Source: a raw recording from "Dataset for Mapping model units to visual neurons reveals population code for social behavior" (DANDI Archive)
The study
The authors ask how the types of lobula columnar (LC) neurons, which carry visual signals from the fruit fly's optic lobe to its central brain, together encode the sight of a female and guide male courtship. They silenced LC types in courting males and imaged calcium in five types (LC6, LC11, LC12, LC15, LC17).

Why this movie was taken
It is one of many recordings collected to measure LC responses to visual stimuli. A head-fixed male Drosophila (4-7 days old) on an air-supported ball faced a screen on its right showing moving spots or an animated female. The tissue is one optic glomerulus in the right hemisphere, the massed axon terminals of one unnamed LC type. GCaMP6f brightens with calcium. Left: single-plane two-photon fluorescence. Right: smoothed rise above each pixel's 25th percentile in this clip (black 0, white 64 raw units). The clip is a 59.7 s excerpt, about 0.3 s per frame, each averaging 15 raw frames. Sideways motion was cancelled with rigid shifts, edges mirrored; movement in depth can still change shape and brightness. Speckle is photon noise. Stimulus times and scale are not recorded; orientation may be rotated or mirrored.

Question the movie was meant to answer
Does calcium in these terminals change during the visual session, and if so, when and where?

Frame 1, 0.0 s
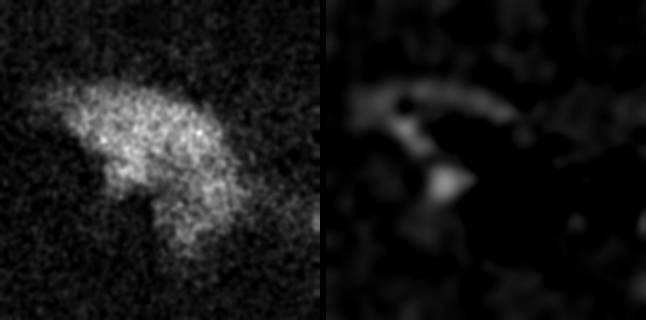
This curved mass is one optic glomerulus, where the axons of a single LC type converge. Each LC neuron spreads dendrites over a small patch of the lobula, picks out a visual feature, and sends its axon here to drive central-brain neurons, some of which steer courtship. In LC types generally, the retinal map is largely lost as the axons intermingle, so the glomerulus tends to report that a feature is present more than where it lies. When LC cells depolarise, voltage-gated channels admit calcium into the terminals, triggering transmitter release; GCaMP6f binds that calcium and brightens within a fraction of a second, then fades more slowly. The experiment asks whether moving spots or a fictive female produce such rises.

At present the terminals are probably near rest. GCaMP6f fills the whole arc at moderate brightness, which reflects indicator abundance as well as resting calcium. Nearly all of the interior sits at or below its own low baseline, while the modest rises follow the outer margin and the inner notch. Synaptic drive to the shared population should lift the interior too, so this edge pattern more likely reflects a slightly different tissue position or depth, though a small local calcium signal at the notch remains possible.

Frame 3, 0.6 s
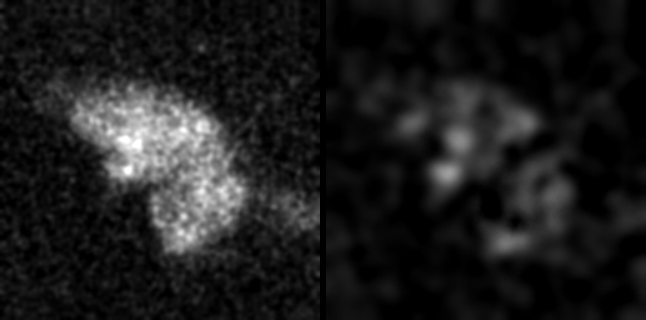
The terminals still show no clear shared calcium response. The rim pattern seen at the start has gone within 0.6 s, and the GCaMP6f rise is now weak and patchy through the interior, reaching first the upper arm and then the lower lobe. The outline changed over the same interval: the thin upper end faded, the lower lobe became fuller and sharper-edged, and faint tissue appeared beside it. Axons cannot rearrange that fast, so the brain probably moved slightly in depth, bringing different terminals into the plane. This supports the earlier reading of the margin signal as positional. A small calcium increase could be mixed in, since the interior has risen from at or below its baseline, but motion alone could do this.

The small lobe beside the notch is the steadiest feature, staying raised throughout and now among the brightest GCaMP6f. Its terminals may hold more calcium, or simply sit better in the plane; this interval cannot separate the two.

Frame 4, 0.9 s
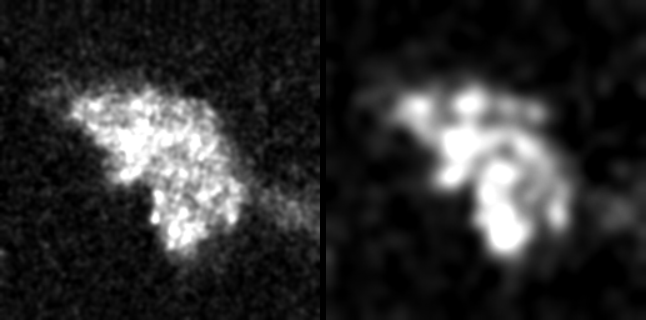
The LC terminals now probably show their first shared calcium response. Within 0.3 s the GCaMP6f rise went from weak and patchy to strong through most of the glomerulus, including the interior that synaptic drive should lift. A feature on the screen may have depolarised many LC neurons together, opening calcium channels in their terminals and promoting transmitter release; without stimulus times, that trigger is a guess. The abrupt onset suits GCaMP6f.

The rise is uneven: strongest in the upper arm beside the notch and down the notch side of the lower lobe, where it reaches the display ceiling, and weaker toward the outer margin. These terminals may be more active, denser or richer in indicator, so the pattern need not map where the stimulus was. The lower lobe's outline also narrowed, so movement in depth probably shapes part of it, but the broad interior brightening is harder to explain by motion alone. Whether it decays smoothly will test this.

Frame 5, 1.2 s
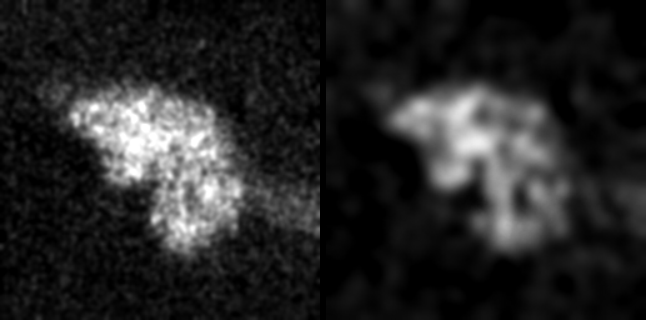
The terminals' rise is already fading, about as fast as GCaMP6f can report calcium being pumped out and buffered once channels close. If LC neurons were driven at 0.9 s, that drive was probably brief, or has since weakened.

The fall is uneven, however. The lower lobe lost about half of its strong rise within 0.3 s, whereas the upper arm lost only about a fifth, so the terminals there and around the notch stay clearly raised, if below their peak. Over the same interval the lower lobe regained its fuller, rounder outline, so movement in depth probably carried some of its bright terminals into the plane at 0.9 s and out again. I would therefore put less weight on that lobe's peak as evidence of calcium than the last note did.

A moderate rise still spans much of the interior, above the weak, patchy level at 0.6 s. That fits a modest shared calcium response decaying beneath the motion, but one falling step cannot yet establish a smooth decay.

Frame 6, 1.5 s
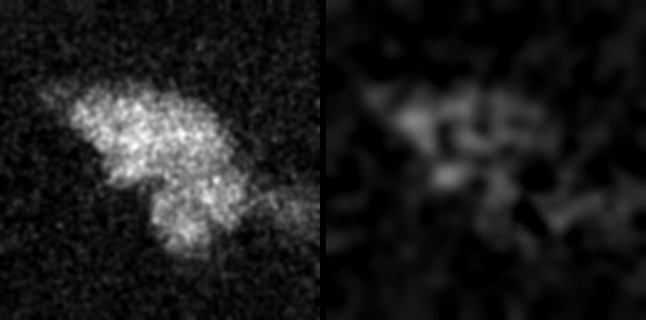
The shared calcium response has now largely ended. Within 0.3 s the GCaMP6f rise has dropped to a weak, patchy level through the glomerulus, much like that before the peak. The upper arm is the best evidence: its terminals beside the notch dimmed most, while the main outline there barely changed, so falling calcium explains this better than movement. Two successive falling steps make a brief burst of LC drive more plausible, with channels closing, calcium being cleared and GCaMP6f releasing it over about 0.6 s. Transmitter release has probably subsided too, though the indicator cannot show that directly.

The lower lobe is less informative. Its outer side has pulled in and parts are at or below baseline, while faint tissue beside it is clearer, so depth probably shifted again. The small lobe by the notch dimmed less and remains among the brightest spots, as does the end of the upper arm. Residual calcium or a favourable plane could explain either.

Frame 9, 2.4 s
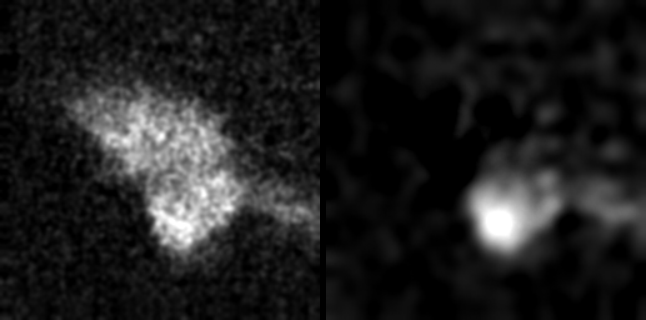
The lower lobe's terminals now brighten alone, a different pattern from the broad rise at 0.9 s. The earlier response first finished fading, leaving almost the whole glomerulus near baseline at 1.8 s, which strengthens the case for a brief burst. GCaMP6f then rose in the lower lobe over about 0.6 s, reaching the display ceiling near its tip, while most of the upper arm fell to or below baseline.

Drive shared by intermingled LC axons should lift both parts, so this split points partly to depth movement. The upper arm's end and the small lobe by the notch have faded, and the strand beside the glomerulus, possibly axons, is clearer. The small lobe's earlier brightness therefore probably owed much to the plane.

Yet the lower lobe kept much the same outline during its steepest brightening, so a local calcium rise, perhaps from a subset of LC axons, remains possible. Its decay against its outline should help separate these.

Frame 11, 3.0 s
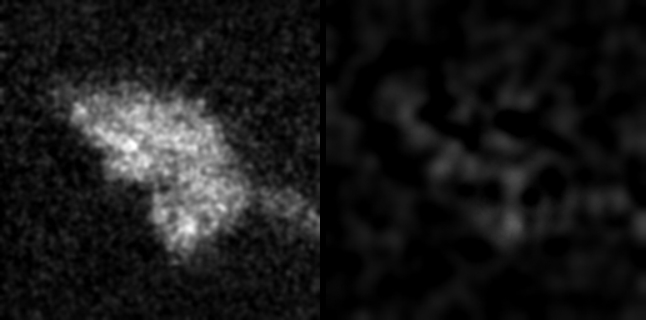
The lower lobe's terminals have returned almost to baseline, ending their separate rise. Their GCaMP6f signal at least halved by 2.7 s, then faded to faint patches by 3.0 s, a time course the indicator could follow if calcium entry stopped and calcium was being cleared. The lobe kept nearly the same outline and tip through the steepest fall, which on its own would leave room for a brief local calcium rise in a subset of LC axons.

The neighbouring parts favour depth movement instead. While the lower lobe and the strand each lost about a third of their total brightness, the small lobe by the notch and the upper arm's thin end both brightened by more than half, starting at 2.7 s. Calcium clearance in one part cannot brighten another at the same moment, so the plane probably shifted back, bringing different terminals into view; a small shift could do this without much altering the lobe's outline. No shared rise spans the glomerulus now, so most of this LC population is probably near rest.

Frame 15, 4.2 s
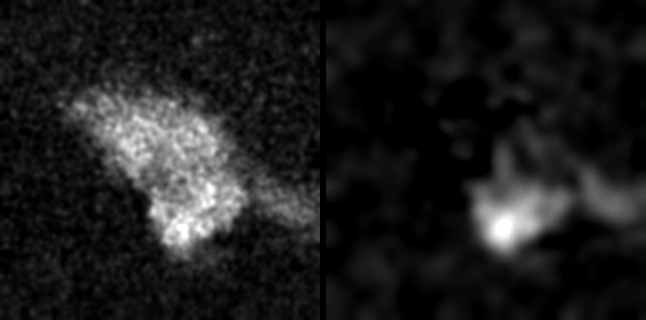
The lower lobe's terminals brighten alone for a second time, and the repeat again favours depth movement. After staying weak and patchy through 3.6 s, their GCaMP6f rise became moderate at 3.9 s and reached the display ceiling at the tip by 4.2 s, about as gradually as before. As at 2.4 s, the upper arm stayed at or below baseline along the notch, the small lobe there was lost, and the neighbouring strand brightened. This time the notch itself flattened. Axons cannot reshape like that in under a second, so the plane has probably moved back toward the depth sampled at 2.4 s, where the lower lobe is brighter.

Calcium could still contribute. If the strand is the axons feeding this glomerulus, a subset of active LC neurons might brighten both strand and lobe, but that would not explain the changed notch. No drive shared across the population is evident.

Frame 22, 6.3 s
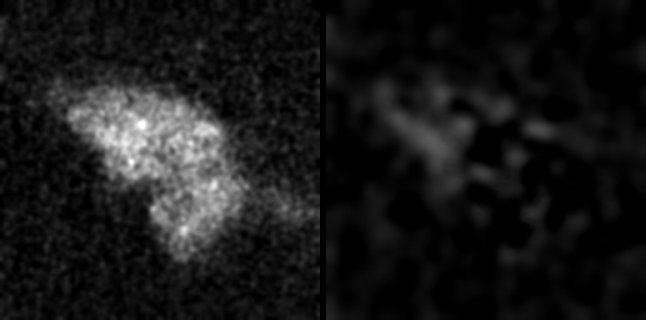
The lower lobe's terminals have lost their second separate rise, but not as one calcium transient decaying. Their GCaMP6f signal fell steeply by 4.5 s, stayed modestly raised with small fluctuations through 6.0 s, then dropped to or below baseline by 6.3 s. With calcium entry stopped, pumping and buffering should give a continuing decline. The plateau therefore needs either weak, sustained drive to some LC axons or a plane held partway toward the lobe-bright depth.

Depth movement fits better. The notch reopened with the first drop, and the neighbouring strand dimmed then and again at the end. As the lobe faded at 6.3 s, the upper arm's notch side gained a weak rise and the thin tissue beyond its end became clearer. This exchange between the two parts resembles the change at 3.0 s and again speaks against a calcium rise confined to the lobe. A small calcium contribution remains possible, but no shared response spans the glomerulus, so most terminals are probably near rest.

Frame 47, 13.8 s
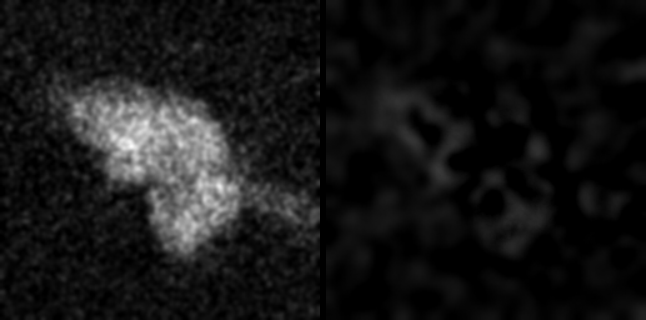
The LC terminals show no clear shared calcium response over these 7.5 s, and most are probably near rest. The lower lobe instead rises three times: briefly at 6.6 s, then at 8.4–9.6 s and again at 10.5–11.4 s, with only a short dip around 10.2 s between the last two. It falls to or below baseline by 12.0 s. The 6.6 s rise differs a little, because the upper arm carries weak patches with it, so slight shared drive is possible there.

The two longer rises come with a brighter neighbouring strand and loss of the small lobe by the notch. By 12.3–12.6 s this reverses: the small lobe brightens while the lower lobe and strand fade. Repeated trading between parts, tied to shape, points to the brain rocking in depth, perhaps as the fly moves its body or muscles pull on the brain. Drive to intermingled LC axons should not dim one part while lifting another.

By 13.8 s both parts carry only faint, patchy GCaMP6f rises, while the notch is only partly open and the strand still visible, as expected if the plane sits between the two depths. Weak activity in a few axons cannot be excluded.

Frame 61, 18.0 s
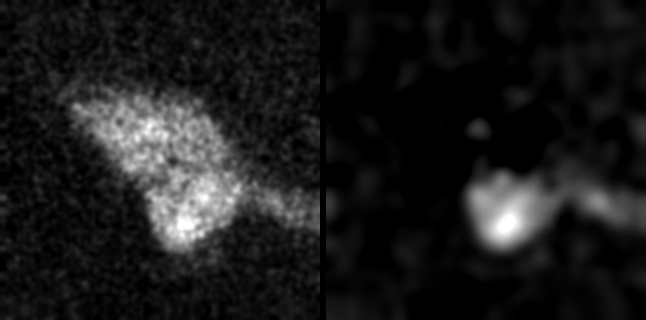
The lower lobe's terminals reach the display ceiling again, most likely because the brain has moved back to the lobe-bright depth rather than because the LC population has been driven. The swing first went the other way: from 14.4 to 15.6 s the lobe lay near or below baseline and the neighbouring strand was mostly faint, while the small lobe by the notch and the upper arm's notch side held weak rises.

The return came in two steps. Within 0.3 s, at 16.2 s, the lobe went from a faint to a fairly strong GCaMP6f rise; it slackened to a weak one by 17.1 s, recovered at 17.4 s and climbed steeply by 18.0 s. Both strong points, 16.2 and 18.0 s, bring the combination seen at 4.2 s: a brighter strand, loss of the small lobe and an upper arm mostly near or below baseline. Weak calcium entry in a subset of axons could contribute to the fluctuation between them, although a smaller depth shift would also explain it, since the strand brightens with the lobe at both peaks. Nothing indicates shared drive across these terminals.

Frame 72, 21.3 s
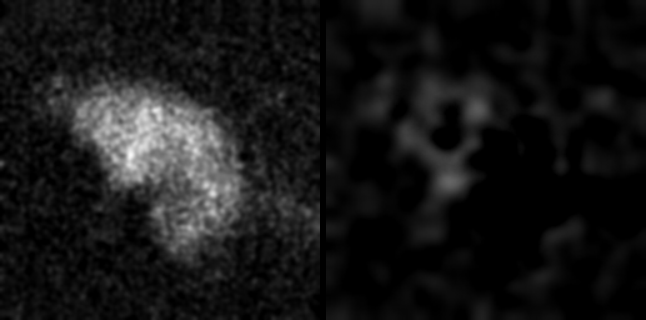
The lower lobe's terminals hold a fluctuating rise for almost 3 s, then lose it completely as the brain most likely swings back in depth. By 21.3 s, within 0.6 s of a strong rise, the lobe is at or below baseline; the notch has opened wide, the neighbouring strand has almost gone and the upper arm's notch side has gained a weak rise. Calcium clearance could dim the lobe, but it could not reopen the notch.

The earlier fluctuation is less easily assigned. GCaMP6f fell from the display ceiling to a weak-to-moderate level by 19.2 s, then recovered by 19.8–20.1 s, while the lobe's outline stayed much the same and the notch remained shallow. The strand dimmed and recovered alongside it. If the strand carries the incoming axons, a subset of LC neurons may have fired intermittently, though smaller depth shifts could produce the same pairing. The upper arm stayed mostly at or below baseline until the swing, so shared drive remains unlikely.

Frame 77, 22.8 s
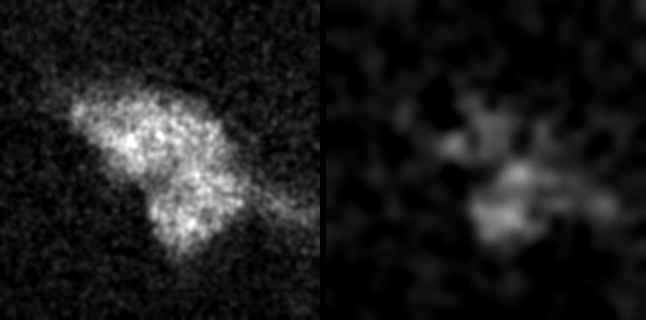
The lower lobe's terminals brighten again, most likely because the brain swings back toward the lobe-bright depth, though a weak calcium rise may now be added. The lobe stayed at or below baseline through 21.9 s, while the upper arm and the small lobe by the notch held weak rises. By 22.2 s both parts carried only faint patches; GCaMP6f then became moderate in the lobe and neighbouring strand at 22.5 s and somewhat stronger at 22.8 s, short of the display ceiling. The notch became shallower and the small lobe lost its rise, the familiar signs of movement in depth.

What differs is the upper arm: at 22.8 s its interior gains a weak to moderate rise alongside the lobe, instead of falling below baseline as in most earlier swings. Modest drive shared across LC axons would lift both parts, but an intermediate plane could too. One frame cannot decide; a joint decay without further reshaping would favour calcium.

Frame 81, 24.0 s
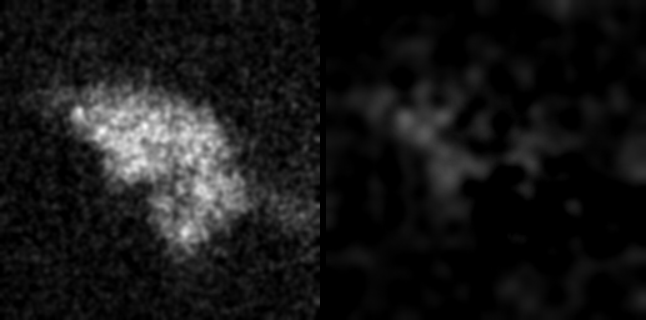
The LC terminals lose their joint weak rise, and most of the decline again looks like the brain drifting in depth rather than calcium being cleared. The first 0.3–0.6 s is the most ambiguous part: GCaMP6f dims in both the upper arm's interior and the lower lobe by 23.1 s, reaching faint patches by 23.4 s, while the notch stays fairly shallow. That partly meets the test set at 22.8 s, so a small, brief drive shared by LC axons remains possible.

From 23.7 s the two parts diverge. The lower lobe drops almost wholly to or below baseline by 24.0 s, whereas the upper arm's notch side and the small lobe there hold a weak rise. The notch reopens as well, and the neighbouring strand, already dimming, becomes faint. Calcium clearance should not raise one part or reshape the notch, so this later phase is probably another swing away from the lobe-bright depth, with most terminals near rest.

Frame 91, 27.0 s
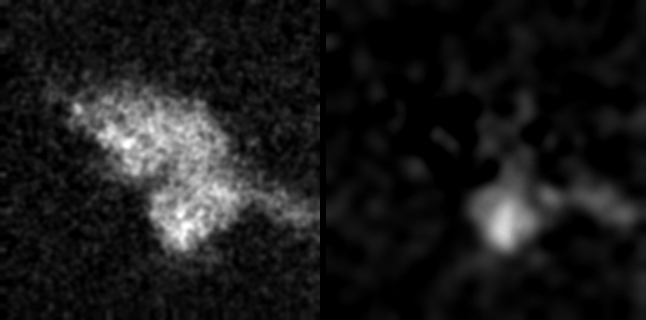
The lower lobe's terminals and the neighbouring strand brighten together again, probably because the brain swings back to the lobe-bright depth. The lobe first stays at or below baseline through 24.9 s while the upper arm holds a weak rise. A weak GCaMP6f rise then appears in the lobe at 25.5 s, becomes moderate at 26.1 s, slackens at 26.4 s and is strong by 27.0 s, when most of the upper arm's notch side falls to or below baseline and the small lobe there loses its rise.

The strand becomes about 60% brighter between 24.0–25.2 s and 27.0 s without changing its width, and now visibly meets the lobe, which strengthens the guess that it is the axon bundle entering the glomerulus. Calcium in those axons and a plane that cuts them more squarely would look alike in the strand itself; the simultaneous loss of the small lobe is what favours a plane shift. Yet the notch stays partly open this time, so activity in a subset of LC axons could add to the final rise. The weak joint rise around 26.1–26.4 s could be slight shared drive or an intermediate plane.

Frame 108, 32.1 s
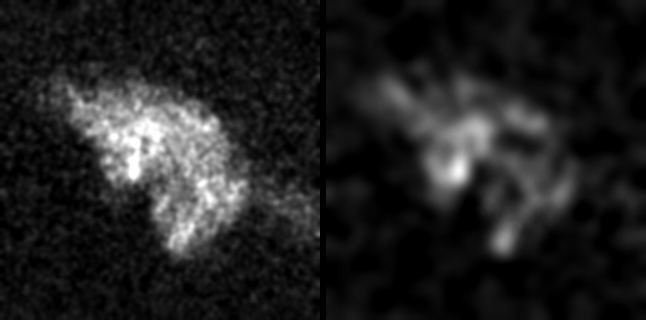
The LC terminals now probably show their strongest candidate for shared drive since 0.9 s. At 31.2–31.5 s they carried only weak, patchy GCaMP6f rises; the upper arm and the small lobe by the notch begin to gain at 31.8 s, and by 32.1 s a rise spans the upper arm and its end, continues along the outer side and reaches the lower lobe's tip, coming close to the display ceiling in the small lobe. The upper arm's interior is about a fifth brighter than usual. A visual feature may have depolarised many LC neurons together, admitting calcium across their terminals, though the trigger is unknown.

Depth movement is clearly mixed in: the notch has opened wide, the upper arm's thin end has reappeared and the neighbouring strand is faint. Yet earlier swings to this depth gave only weak upper-arm rises and left the lower lobe dark, so movement alone explains this less well. Much of the lower lobe is still only weakly raised, probably because of the plane.

Before this, the lower lobe's rise weakened by 28.2 s, recovered at 28.8–29.7 s, faded by 30.3 s and returned modestly around 30.9 s, resembling the earlier swings. A decay with the notch still open would favour calcium.

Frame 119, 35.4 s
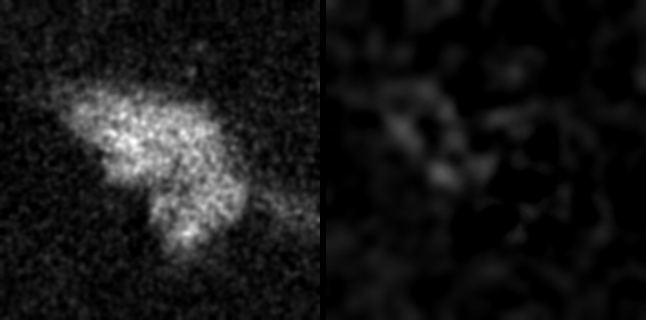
The LC terminals lose their broad rise over about 3 s, which supports shared drive at 32.1 s. In the upper arm, GCaMP6f stays at its peak through 32.7 s, even spreading over the outer side as the small lobe by the notch dims. It then falls unevenly to about half by 33.6 s, lingers at a weak level through 34.8 s and is nearly gone by 35.4 s. The notch stays open for most of this, meeting the test set in the last note. So drawn-out a fall, compared with under a second after 0.9 s, is slower than one brief burst would leave, so these LC axons were probably still being driven, ever more weakly, while calcium was being cleared.

Depth movement still shapes the details: the lower lobe gains a weak rise at 33.6 s and is largely at or below baseline by 34.2 s. At 34.5 s it brightens again together with the neighbouring strand while the small lobe dims, a brief swing toward the lobe-bright depth, and at 34.8 s weak rises span both parts. That joint moment could be a slight renewed transient or an intermediate plane. Most terminals are now probably near rest.

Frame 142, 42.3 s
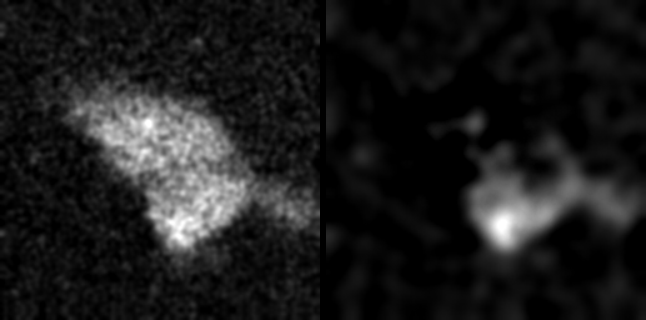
The LC terminals probably receive two slight shared drives, around 36.0–36.3 s and 39.6–39.9 s, on either side of a long swing away from the lobe-bright depth. At 36.0–36.3 s the upper arm's interior and the small lobe by the notch gain a moderate GCaMP6f rise while the lower lobe stays near baseline, and by 36.6 s it has halved. Depth alone usually leaves the arm's interior flat, so a little calcium is likely, though the dark lower lobe limits confidence.

From 36.6 to 39.3 s the lower lobe lies at or below baseline and the neighbouring strand nearly vanishes at 37.8 s, as in earlier swings. A weak rise in the arm at 39.6 s then becomes moderate at 39.9 s and reaches the lower lobe with the notch open. The lobe's share is almost gone 0.3 s later as the small lobe regains brightness, so part of this moment is a flick of the plane; weak patches remain through 41.1 s. The triggers are unknown.

The final change is different: by 42.3 s the lobe's tip reaches the display ceiling and the strand brightens, while the notch flattens and most of the upper arm drops to or below baseline. Movement explains that trade better than shared drive.

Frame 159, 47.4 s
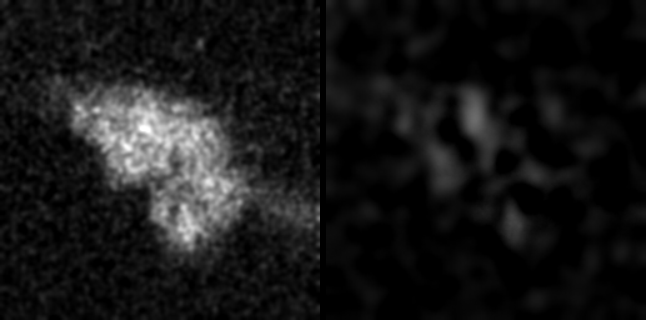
The LC terminals show no convincing shared drive over these 5 s, and most are probably near rest while the brain swings in depth and then drifts away from the lobe-bright depth. The lower lobe's GCaMP6f signal drops from the display ceiling to a weak rise by 42.9–43.2 s, as the notch reopens and the neighbouring strand weakens, which supports reading the 42.3 s peak as mainly movement.

A second strong lobe rise follows at 43.5–43.8 s, nearly as high, and is mostly lost by 44.1 s. The strand brightens with it, the small lobe by the notch loses its rise and the upper arm stays near or below baseline, so this is most simply the same depth revisited. The lobe then holds a weak to moderate rise through 46.2 s, with the strand still visible and the upper arm patchy. A plane held partway would sustain this, although low, intermittent firing in a few LC axons could too.

At 46.5 s faint rises span both parts. By 47.4 s most of the lobe is near or below baseline and the strand has dimmed, while the upper arm's interior and the small lobe gain weak rises. This opposite change fits another depth swing better than calcium clearance alone.

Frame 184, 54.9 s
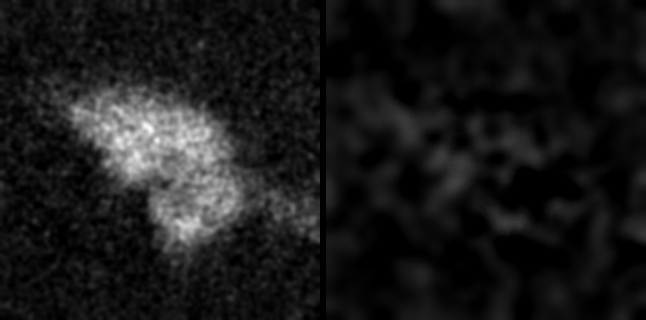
The LC terminals may receive one modest shared drive at 49.8–50.4 s, partly hidden because everything else darkens. From 49.5 to 51.0 s the signal outside the glomerulus falls to a lower floor, which subtracts from the tissue too and makes GCaMP6f rises look small or absent. Against that steady floor the upper arm's interior still brightens by about a tenth at 49.8 s, holds to 50.4 s and is back down by 51.0 s, with a smaller gain in the lower lobe at 50.1 s. A rise and fall while the floor stays constant is hard to blame on the floor itself, and the strand keeps its brightness, so depth explains it poorly. The lower lobe's apparent loss at 49.5–49.8 s is mostly this darker floor.

Other recordings in this dataset show similar drops. The drop may be stray light from the screen disappearing; if so, darkening may have excited these LC neurons, but that is a guess.

With the background restored, the familiar depth swings return: the lower lobe and strand brighten at 51.6–51.9 s while the small lobe by the notch fades, and the lobe's tip brightens again at 54.0 s. By 54.9 s only faint rises remain, so most terminals are probably near rest.

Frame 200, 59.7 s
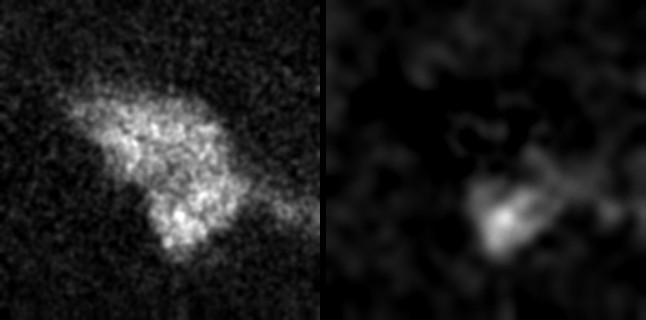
The LC terminals probably receive one more shared drive at 55.8–56.4 s, comparable to that at 32.1 s, before the clip ends on another depth swing. The signal outside the glomerulus falls from 55.2 s to a floor by 56.1 s, so GCaMP6f rises are understated; even so, moderate rises reach the upper arm and parts of the lower lobe at 56.1 s while the notch stays open. Allowing for the darker floor, the upper arm brightens by about a fifth. It fades by 57.0 s while the floor stays constant, so the darkening did not create the rise, and a decay under a second suits a brief burst. The gradual fall and abrupt return of the background at 57.3 s could be a dark object growing on the screen and then vanishing. Some LC types respond to dark looming objects (PMC5293491; PMC7744102), but this link is a guess.

Depth movement overlaps both ends. At 55.2–55.5 s and again from 57.0 to 58.5 s the lower lobe lies at or below baseline and the neighbouring strand is faint, while the small lobe by the notch brightens at 57.3–57.9 s. By 59.4–59.7 s the lower lobe is strong, the strand brighter, the notch flattened and most of the upper arm below baseline, the familiar lobe-bright plane.

Across the clip, shared calcium rises are most plausible at 0.9, 32.1 and 56.1 s, less so around 50 s and weakest at 36.3 and 39.9 s.

